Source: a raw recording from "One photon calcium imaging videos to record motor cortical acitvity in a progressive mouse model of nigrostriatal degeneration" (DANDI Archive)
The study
MitoPark mice, which gradually lose nigrostriatal dopamine neurons, and control mice were recorded repeatedly at several ages during a reach-to-grasp task, to ask how primary motor cortex (M1) activity and skilled movement relate to declining striatal dopamine.

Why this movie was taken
It is one of many sessions in that collection, not chosen for its content, and may be uneventful. MitoPark mouse ncb1895, 16 weeks old, freely moving; reach times are not given. Viral CaMKII-GCaMP6f labels excitatory neurons (brighter when calcium rises); the field is listed as layer 5 intratelencephalic neurons, seen from the side through a prism lens with a head-mounted one-photon microscope. Left: fluorescence with out-of-focus glow; any blood vessels look dark. Right: same field, local dF/F minus its 25 px blur, zeroed at each pixel's 25th percentile, -0.3% (black) to +3.3% (white); field-wide changes are removed, and vessel edges can show with motion or width changes. Recorded at 20 Hz, 7 raw frames averaged per movie frame (0.35 s), 171 frames, 0 to 59.45 s, an excerpt of a longer recording. No motion or bleaching correction. Scale not recorded; orientation may be rotated or mirrored.

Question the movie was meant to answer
Which spots in the M1 field change in local calcium signal during the session, when, and how are they distributed in space and time?

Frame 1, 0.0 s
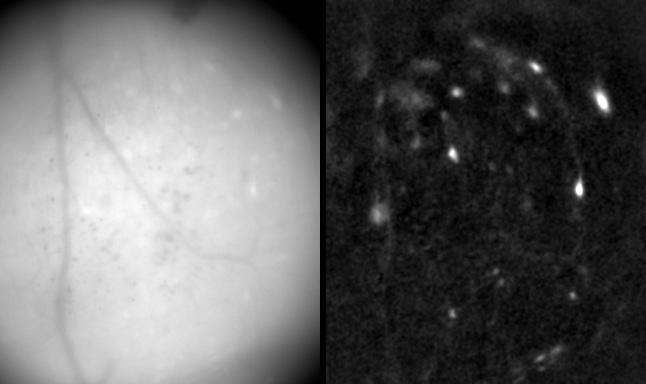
Excitatory neurons of mouse M1, listed as layer 5 intratelencephalic cells, carry CaMKII-driven GCaMP6f. These cells project to other cortical areas and to striatum on both sides, helping to shape skilled forelimb movement. When one fires, calcium enters through voltage-gated channels and GCaMP brightens, then dims over several hundred milliseconds as calcium is pumped out and buffered, so each 0.35 s frame blends spikes into a burst-scale signal. In MitoPark mice, dopamine neurons lose mitochondrial function and degenerate gradually; in other work striatal dopamine release is already reduced at 16 weeks [PMC6940785], though this movie cannot show that. The recording asks which M1 cells become active, and when.

At the start, activity is sparse. About sixteen compact, soma-like spots stand above their own low baselines, the strongest lying well apart on the side of the branching vessel away from the long vessel, while most of the field is quiet. Hazier patches between the two vessels near their junction are probably out-of-focus cells or neuropil. A broader spot lies against the long vessel, so vessel motion could contribute there. One frame cannot tell whether these cells are starting, sustaining or ending a transient. The vessels, dark because blood absorbs light, supply this tissue and serve as landmarks.

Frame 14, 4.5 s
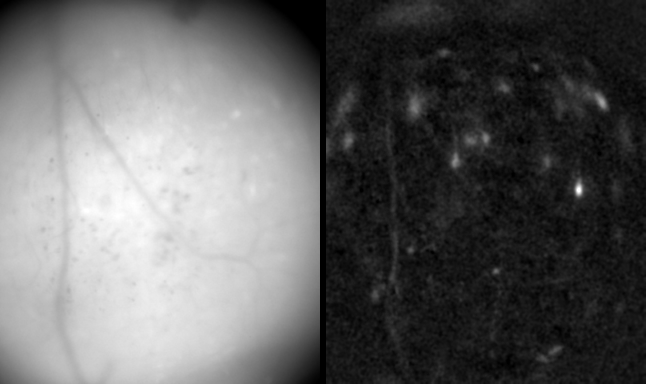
M1 activity passes from one small set of excitatory cells to another, with no sign of the population firing together. Several cells active at the start fade within about 2 s, as expected once firing stops and calcium is cleared. The outermost bright cell declines over the whole 4.5 s, slower than a single GCaMP6f transient, so it probably kept firing at a falling rate. The teardrop-shaped cell stays active, dipping near 3 s and partly recovering by 3.8 s, which suggests renewed spiking. A thin process, probably its apical dendrite, runs from its tapered end until about 1.4 s and then fades.

Other cells join at different times: a small one beyond the branching vessel peaks around 2–3 s, and an elongated pair at the far margin brightens near 3.1 s. Hazy patches beside the branching vessel are probably out-of-focus cells. The line along the long vessel at 4.5 s more likely reflects vessel movement or width change than neuronal calcium.

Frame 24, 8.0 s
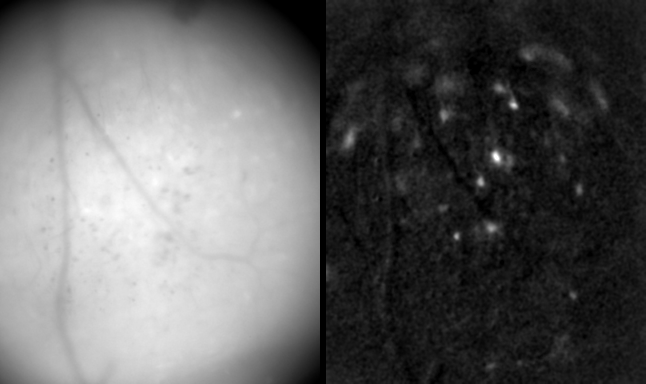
M1 activity shifts to a new set of excitatory cells, with a brief low point between. A loose row of small cells beyond the branching vessel is active around 5.2–5.6 s and mostly fades by 6.3 s. The brightest cell at 4.5 s dims gradually and is still faintly active at 8.0 s, so it probably kept firing at a falling rate.

Between 6.3 and 7.0 s, several separated cells brighten close together in time. Shared input could do this, but no more cells start then than independent, staggered firing would often give. No reach times are given, so this cannot be tied to movement. The central cell, already faint at 6.3 s, climbs until about 7.7 s and stays bright through 8.0 s, implying repeated spiking. A cell nearer the margin fades as its close neighbour brightens, and other cells join along the branching vessel.

The active cells mostly hold position, so large tissue motion is unlikely to explain them. The branching vessel darkens from about 7.3 s, just as the tissue steps sideways by a small fraction of a cell's width, so dilation absorbing more light and slight motion both remain possible.

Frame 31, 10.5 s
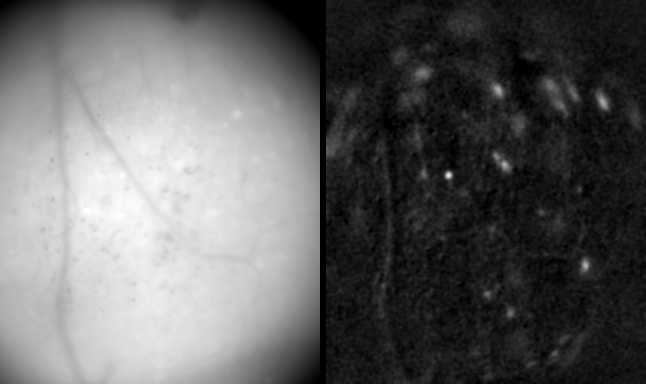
M1 activity again passes between small groups of excitatory cells, and by 10.5 s it has spread to parts of the field that were quiet at 8.0 s. The central cell is brightest through 8.7 s and then dims, while a close neighbour outshines it by 10.1 s. Such adjacent cells can clearly have separate firing times. The elongated cell outside the long vessel peaks around 8.4–9.1 s and fades by 10.1 s. The broad haze beside it follows a similar course and is probably out-of-focus cells or neuropil.

Near the vessel junction, a cell builds until about 9.8 s, then declines. A small round cell between the vessels brightens at 8.4 s, again near 9.4 s and most strongly at 10.5 s, suggesting three bursts. Meanwhile, cells at the far margin and beyond the branching vessel's distal end switch on.

The branching vessel's darkening is almost gone by about 9.4 s, although the slight sideways displacement that began with it persists through 10.5 s. Displacement alone therefore explains it poorly; a brief rise in blood content, perhaps through dilation, fits better, though a focus change remains possible. The long vessel's bright edge outlasts the darkening along with the displacement and is probably motion.

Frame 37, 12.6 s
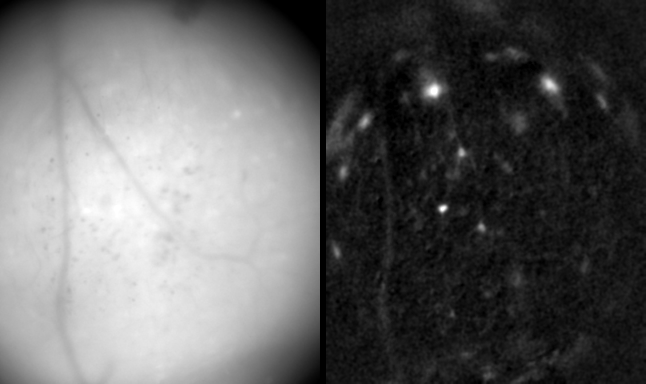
M1 activity hands over again: most cells that dominated at 10.5 s wind down and a few others become strongly active. The small round cell between the vessels fades over about 1.5 s, as do the pair beyond the branching vessel and the cell near that vessel's distal end, consistent with firing slowing while calcium is cleared.

A close neighbour of the round cell appears at 11.5 s, is bright by 11.9 s and stays so through 12.6 s, suggesting a sustained burst. A larger cell beside the branching vessel, near the junction, climbs without pause from 11.2 to 12.6 s, and another far beyond that vessel, already rising at 10.5 s, doubles in brightness over the whole interval; both probably kept adding spikes. Outside the long vessel, activity shifts from one cell to its neighbour between 11.5 and 12.2 s.

At 12.6 s two more cells switch on near the branching vessel. One has a thin process running from its tapered top toward the junction end, probably an apical dendrite, which fits a pyramidal neuron and hints that the pia lies that way.

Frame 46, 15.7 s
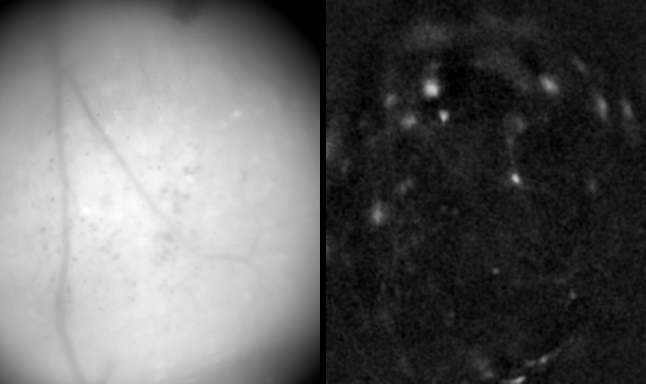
M1 activity keeps turning over, but two cells stay active throughout. The larger cell near the vessel junction stays bright until about 14.7 s and then dims slightly, and the strong cell far beyond the branching vessel declines only slowly. Both outlast a single GCaMP6f transient, so they probably kept firing. The haze above the junction cell, clearest at 13.3–14.0 s, could be its dendrite or an out-of-focus neighbour.

Around them, the small cells prominent at 12.6 s fade over 1–2 s, as does activity in the upper part outside the long vessel. Another small cell peaks at 13.6 s. Between the vessels near the junction, a diffuse signal sharpens into a cell strongest at 14.7 s, while a tapered cell beyond the branching vessel brightens at 14.0 s, dips and returns at 15.7 s, suggesting two bursts. A broader cell beside the long vessel builds by 15.4 s.

At 15.7 s another cell brightens abruptly, with a thin process, probably an apical dendrite, running toward the junction end, supporting the suggested pial direction.

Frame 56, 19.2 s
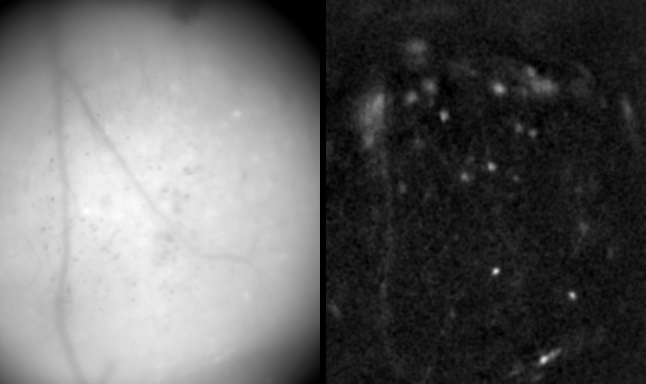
M1 activity turns over once more, and a brief, strong burst passes through two touching cells beside the branching vessel. The cell that switched on at 15.7 s is brightest at 16.1 s; its thin process is lost by 16.4 s, just as the soma begins to dim. The touching pair appears at 16.4 s, builds to a peak near 17.5 s and is much weaker by 19.2 s; a build-up over about 1 s suggests accumulating spikes. At 16.8–17.1 s a thin, straight process rises from the pair at an angle to the vessel, probably an apical dendrite. The longer streak reaching from the pair toward the junction at 17.1–18.2 s instead follows the vessel, so it is more likely a vessel edge.

The junction cell declines gradually. Its small tapered neighbour almost vanishes by 17.5–18.2 s, then reappears at 18.5 s, suggesting repeated bursts. It does not restart alone: between 18.2 and 19.2 s about seventeen separated cells begin to brighten, roughly twice the number expected from independent timing, which suggests shared input. Two small cells far from the junction peak near 17.5 s, dip and recover together by 19.2 s, perhaps through the same drive.

The growing haze outside the long vessel may be out-of-focus cells, though vessel movement could contribute.

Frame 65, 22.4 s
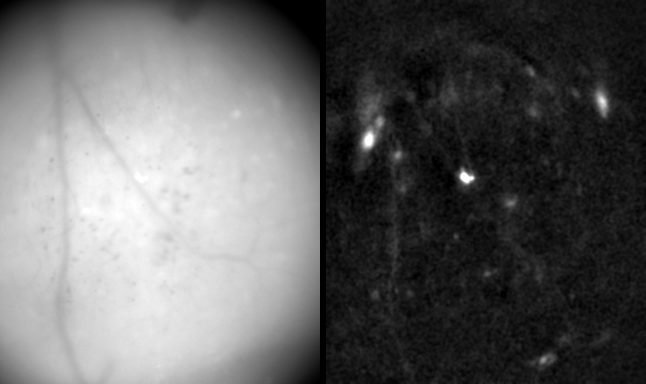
M1 activity narrows from many weakly active cells to a few strongly active ones. Most small cells beyond the branching vessel fade by about 21 s, and the two small cells far from the junction decline together, so their timing still matches. The elongated pair at the far margin dims more slowly, probably still firing for part of that time.

Beside the branching vessel, a cell or touching pair, probably the one that burst near 17.5 s, climbs from weak at 21.0 s to very bright by 21.7 s and holds through 22.4 s, suggesting rapid, sustained spiking. A thin process rises from it at an angle to the vessel, so an apical dendrite is likely here. Between the vessels, another cell bursts briefly at 21.0–21.3 s.

Outside the long vessel, a compact cell emerges from the haze at 19.6 s, dims, then rebounds strongly at 22.4 s, making neuronal calcium a better explanation for part of that signal than vessel movement. Near the opposite margin, an elongated cell builds over about 1 s as its neighbours fade.

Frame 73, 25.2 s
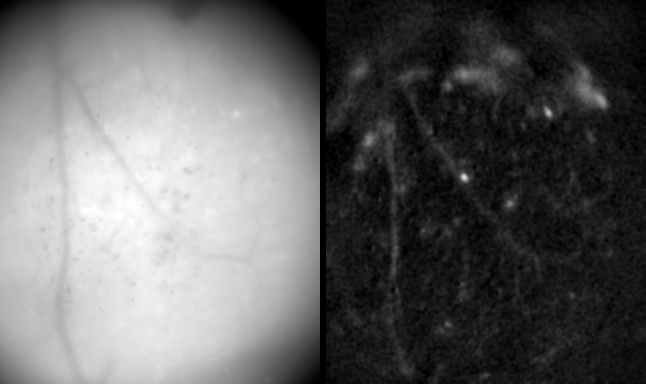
M1 activity spreads from a few strong cells to a scattered set, then gives way to dim, diffuse signal. The bursting pair beside the branching vessel stays very bright through 23.1 s and then separates: the smaller cell fades to about a third by 24.5 s, with the probable apical dendrite that rises from its side lost by 23.4 s, while the larger declines slowly and still keeps over half its signal at 25.2 s. Even touching cells can therefore end a burst at different times, the larger probably through continued, slowing firing. A close neighbour on its junction side is active only around 23.8–24.1 s.

Nearer the junction end, a cell appears at 22.7 s, is strong from 23.4 to 24.1 s and has mostly faded by 25.2 s, suggesting a burst of about a second. Three small cells far from the junction stand out together at 23.4 s, perhaps through shared input, while the compact cell outside the long vessel declines.

By 24.8–25.2 s broad patches arc across the probable pial side. They could be neuropil, dendrites or out-of-focus cells, but both vessels also turn paler across their width, so a fall in blood content, or slight motion, may contribute. A sharp new cell nearby at 24.8 s is more convincingly neuronal.

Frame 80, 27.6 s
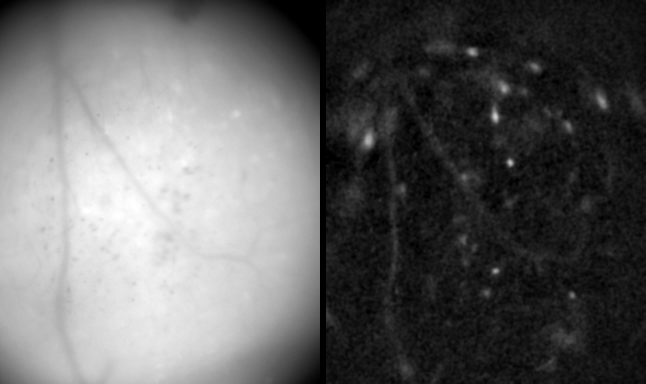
M1 activity condenses out of the diffuse arc into separate excitatory cells, then spreads to others. On the probable pial side, a compact cell sharpens from the haze at 25.9 s, peaks near 26.6 s and fades over the next second, so at least part of the arc was probably neuronal. The rest dims while both vessels remain pale, so reduced blood absorption alone does not account for it.

Just deeper, a teardrop-shaped cell switches on at 26.9 s and is strongest at 27.3 s. Its tapered end points toward the probable pia, which fits an apical dendrite, though its neighbour's glow may fill the gap. A small round cell follows nearly the same time course, perhaps through shared input, and two cells far from the junction appear together at 27.3 s.

The cell beside the branching vessel dwindles, while the elongated cell at the margin opposite the long vessel rebrightens by 25.5–25.9 s, probably with a new burst, and then declines slowly. Outside the long vessel, a cell rebrightens abruptly at 27.6 s.

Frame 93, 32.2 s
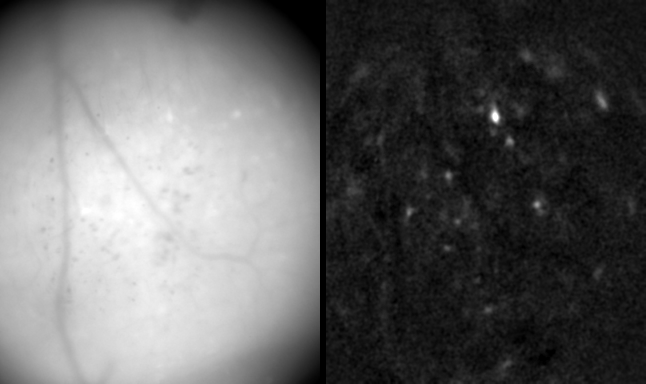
M1 activity contracts from a scattered set of excitatory cells to one dominant burst, then a few weak cells join. The teardrop-shaped cell dips at 28.3 s, partly recovers by 29.0 s and is intensely bright by 30.1 s, standing out even against the raw glow. It dims only gradually through 32.2 s, so it probably fired strongly, then kept spiking at a falling rate. At 29.0 s a thin process rises from its tapered end past its neighbour toward the probable pia, making an apical dendrite more convincing than the neighbour's glow.

Two cells on its pial side are active together at 28.3–29.0 s and nearly silent by 30.1 s, while the cell outside the long vessel fades over about 2 s. The elongated cell at the far margin peaks near 29.0 s and declines slowly.

Around 30.1 s vessel edges and static specks gain relief-like edges, indicating slight tissue motion. Beyond the branching vessel, a small cell brightens abruptly at 31.5 s; by 32.2 s weak cells appear between the vessels and just deep to the teardrop cell.

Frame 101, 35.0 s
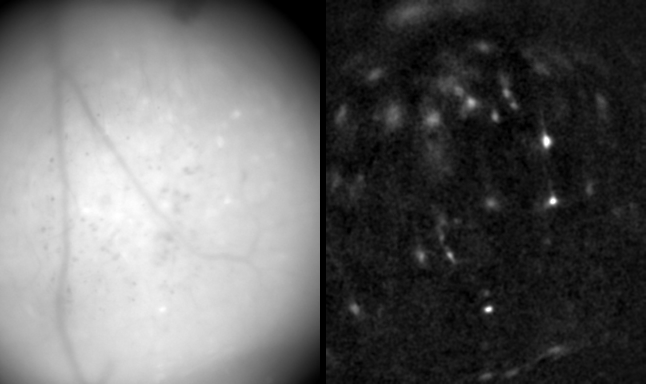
M1 activity moves from the teardrop cell's fading burst to a broad, nearly synchronous recruitment. The teardrop cell stays bright through 32.5 s, then dims over about 2 s, probably as firing slows and calcium is cleared. Its junction-side neighbour becomes active by 33.2 s, just as it declines. Far from the junction, a small round cell climbs from weak at 32.2 s to very bright by 33.6 s and stays there, implying sustained spiking.

Between 33.9 and 34.6 s, many separated cells brighten across the probable pial side, between the vessels and outside the long vessel. This is the clearest grouped activation so far and suggests shared input, though its link to movement is unknown. Two cells beyond the branching vessel become intense, with thin processes, probably apical dendrites, running toward the supposed pia. Slight motion accompanies the dark vessel edges at 33.2–33.9 s but cannot readily explain these compact cells; the broader patches are probably out-of-focus cells or neuropil.

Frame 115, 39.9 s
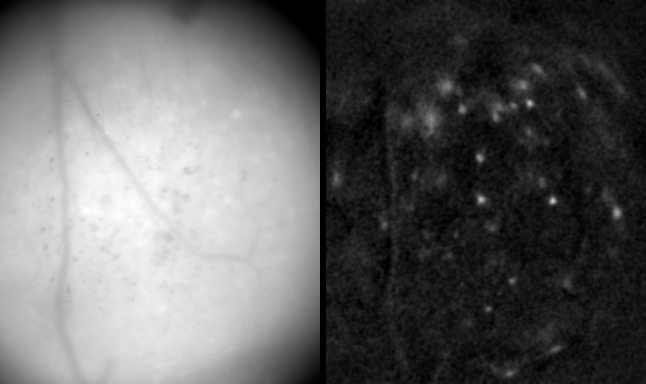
M1's grouped activation breaks up into separate bursts, then a second broad recruitment re-forms activity across the field. Of the two intense cells beyond the branching vessel, the one nearer the probable pia gives way by 36.7 s to a dimmer cluster beside it. The deeper one fades to almost nothing by 38.1 s, then is bright again at 39.2 s, which implies a new burst.

The small round cell far from the junction also fires again: it is nearly dark at 36.7 s, very bright at 37.4–38.1 s, and weak by 39.9 s. Relief along the long vessel at 36.7 s shows tissue motion, so a focus shift may deepen that dip, though neighbouring cells stay visible, including two between the vessels.

Between 37.4 and 38.8 s about twenty widely separated cells begin to brighten, between the vessels, along and beyond the branching vessel and toward the margins, so the active area roughly quadruples. This is slightly more than independent timing would usually give, suggesting shared input again, though less strongly than at 34 s. Tissue displacement is small by 38.1–38.8 s, so motion is a poor explanation. Near the junction, broad halos around the bright cells are probably out-of-focus cells or neuropil. By 39.9 s the group has thinned, and others have joined singly.

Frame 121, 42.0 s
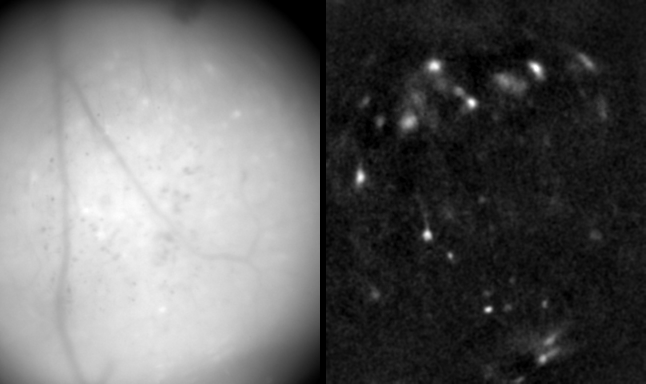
M1 activity hands over almost completely, from the scattered cells of 39.9 s to a new set of excitatory cells that switch on in steps rather than together. The two cells midway along the branching vessel and their companions beyond it dwindle over 1–2 s, probably as firing slows and calcium is cleared. Far from the junction, a small round cell jumps from weak at 40.2 s to very bright by 40.9 s and remains active, implying sustained spiking.

Between the vessels, one cell peaks at 41.3 s and fades as its neighbour brightens through 42.0 s. From 41.6 s, a thin process rises from that neighbour toward the junction end, probably an apical dendrite, again supporting the suggested pial direction. Cells near the junction and across the probable pial side intensify from 40.9 s, and one outside the long vessel ignites at 41.6 s.

Both vessels darken briefly around 40.9–41.3 s, through motion or dilation, but the compact cells keep brightening after this eases, so neuronal calcium fits better.

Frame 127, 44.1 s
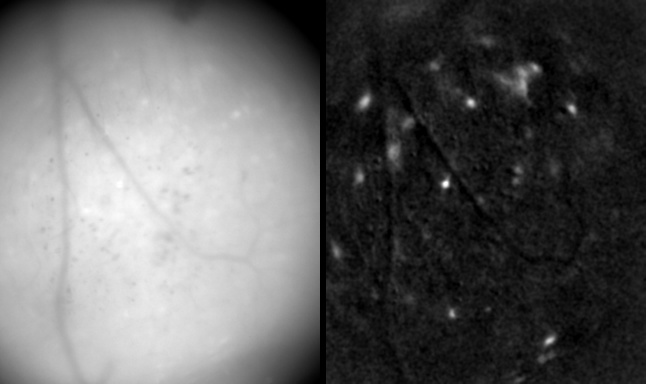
M1 activity hands over only in part: some of the set active at 42.0 s winds down, about half of it is still active at 44.1 s, and separate excitatory cells switch on from 43.7 s. Between the vessels, the cell with the probable apical dendrite dims sharply by 42.3 s as its process disappears, and has lost more than half its signal by 43.0 s, consistent with a burst ending and calcium being cleared. Cells near the junction and outside the long vessel fade over about 2 s, so they probably kept firing at a falling rate.

Tissue moves at 43.4 s, by a small fraction of a cell's width, when both vessels and the static specks gain relief-like edges. As this eases, a cell beside the branching vessel goes from dark at 43.4 s to intense at 44.1 s. Others brighten outside the long vessel, toward the opposite margin and far from the junction. The number of cells starting then is not clearly above what independent timing gives, so shared input, perhaps linked to body movement, is only possible, and a focus shift may contribute. The broad patch along the long vessel is less certain, since vessel displacement could produce it.

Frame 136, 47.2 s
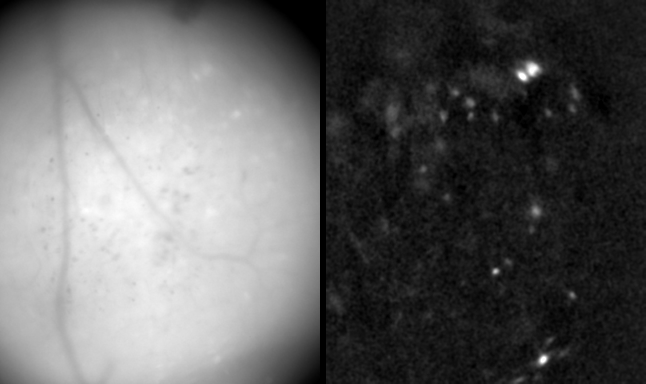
M1 activity resolves from broad patches into compact excitatory cells, dominated by a touching pair on the probable pial side. The pair emerges from haze at 44.8–45.1 s, is intense by 46.2 s and stays so through 47.2 s, implying sustained spiking, while a third spot just deeper fades. The cell beside the branching vessel, by contrast, drops sharply by 44.8 s, which fits a short burst, though tissue motion then may exaggerate the fall. A close, deeper neighbour brightens at 46.2 s with a thin process, probably an apical dendrite, rising toward the supposed pia.

By 46.9 s, three small cells switch on together in a row beneath the pial haze, perhaps through shared input. At the far margin, activity shifts between adjacent elongated cells. Others deeper in the field join singly.

The patches along the long vessel outlast the vessel's relief, fading only by 47.2 s, so out-of-focus cells or neuropil now explain them better than displacement alone.

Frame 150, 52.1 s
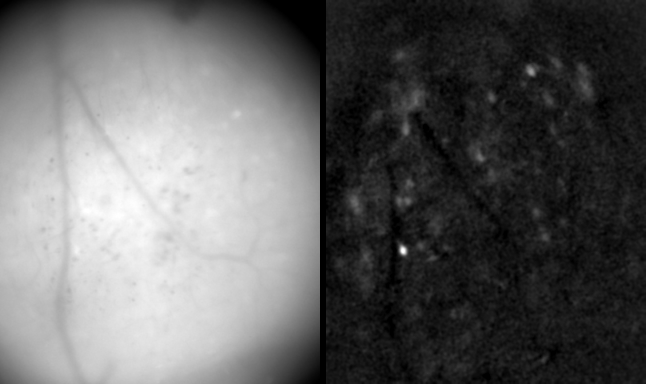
M1 activity winds down from the strong bursts of 47.2 s and passes, in staggered steps, to a few excitatory cells nearer the vessels. In the touching pair on the probable pial side, one cell dims by 47.9 s while its partner brightens, then declines until 52.1 s. Even touching cells can therefore end their bursts separately, and the slow fall probably reflects continued, slowing firing. The cell deeper beyond the branching vessel and those at the far margin also fade over several seconds, whereas the row of small cells is largely gone by 49.0 s.

On the pial side of the junction, a cell appears at 47.9 s, is active through 50.4 s and then fades. Beside the long vessel, another climbs from weak at 50.4 s to intense by 51.4 s and stays bright, implying sustained spiking. A cell beyond the branching vessel fires only briefly around 51.4 s.

At 52.1 s both vessels darken, through dilation or motion, so the diffuse patches around their junction are less certainly neuronal.

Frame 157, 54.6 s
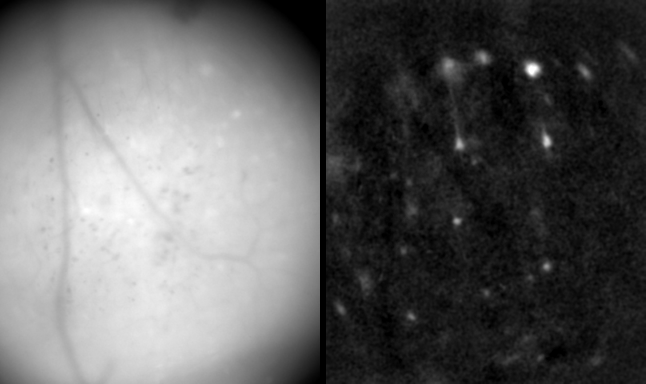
M1 activity hands over from the cells near the vessels to a new set that is strongly active by 54.6 s, including a nearly simultaneous onset in two separated cells. The cell beside the long vessel dims steadily over about 2 s, as expected when firing slows and calcium is cleared. The junction haze peaks near 52.5 s and fades with it, while a cell outside the long vessel is active only around 52.8–53.2 s. On the probable pial side, several neighbours fade by 53.9 s as one round cell among them climbs to intense, suggesting accumulating spikes.

Two small cells near the branching vessel appear at 53.9 s and then weaken. Beyond that vessel, two tapered cells brighten sharply between 54.2 and 54.6 s, perhaps through shared input. From one, a thin process, probably its apical dendrite, runs to a broader pial spot. That spot was already visible at 54.2 s, so it may be a separate out-of-focus cell rather than the dendrite's tuft. Weaker cells deeper in the field are active too.

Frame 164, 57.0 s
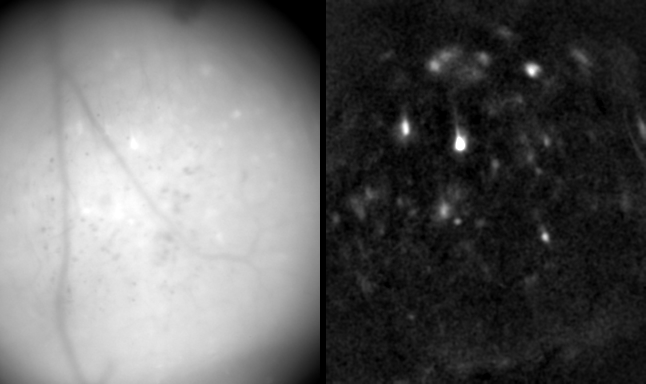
M1 activity narrows to one intensely active excitatory cell, then new cells join singly. The tapered cell beside the branching vessel climbs for over 2 s until it stands out even in the raw glow, so it probably kept adding spikes. Its partner, which brightened with it at 54.2–54.6 s, has lost about half its peak signal by 56.3 s; a shared onset therefore did not mean a shared burst. The broad pial spot dims while this cell strengthens, making a separate out-of-focus cell likelier than its dendritic tuft. Around 56.7–57.0 s, an arc of patches brightens there, probably other cells or neuropil.

The long vessel, darker than usual since 51.8 s, is darkest again at 56.0 s and is still dark at 57.0 s. It stays so while the tissue shifts back and forth, so a sustained rise in blood content, perhaps through dilation, fits better than motion alone. A cell between the vessels appears at 56.0 s and keeps brightening through 57.0 s, which favours neuronal calcium. A deeper cell sharpens from haze, and another ignites near the branching vessel's distal end, while several small, deeper cells fall quiet. The round pial cell peaks near 55.3 s and loses about 40% of its signal by 57.0 s, implying prolonged but slowing firing.

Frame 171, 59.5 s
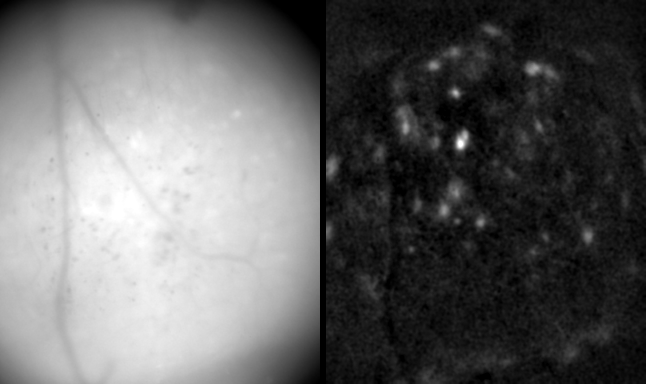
M1 activity moves from one dominant burst to many weaker excitatory cells with staggered onsets. The intense cell beside the branching vessel loses its probable apical dendrite signal between 57.4 and 57.8 s, while its soma is almost undimmed. The soma then falls gradually, by about a third at 59.5 s, probably as firing slows. A touching neighbour emerges on its pial side by 59.1 s, so this handover is between adjacent cells.

The cell near that vessel's distal end falls to about half its signal by 57.7 s and is nearly silent by 58.4 s, a short burst. Within the pial arc, one spot sharpens into a cell peaking around 57.7–58.1 s, supporting a neuronal source for part of the arc. A small round cell just deeper ignites at 58.8 s, and another far from the junction joins from 58.1 s.

Slight motion outlines the long vessel at 58.1–58.8 s, so the haze beside it is less certain. Across the minute, compact cells fire in shifting, mostly staggered groups, concentrated toward the probable pial side and middle of the field; without reach times, none can be tied to movement.

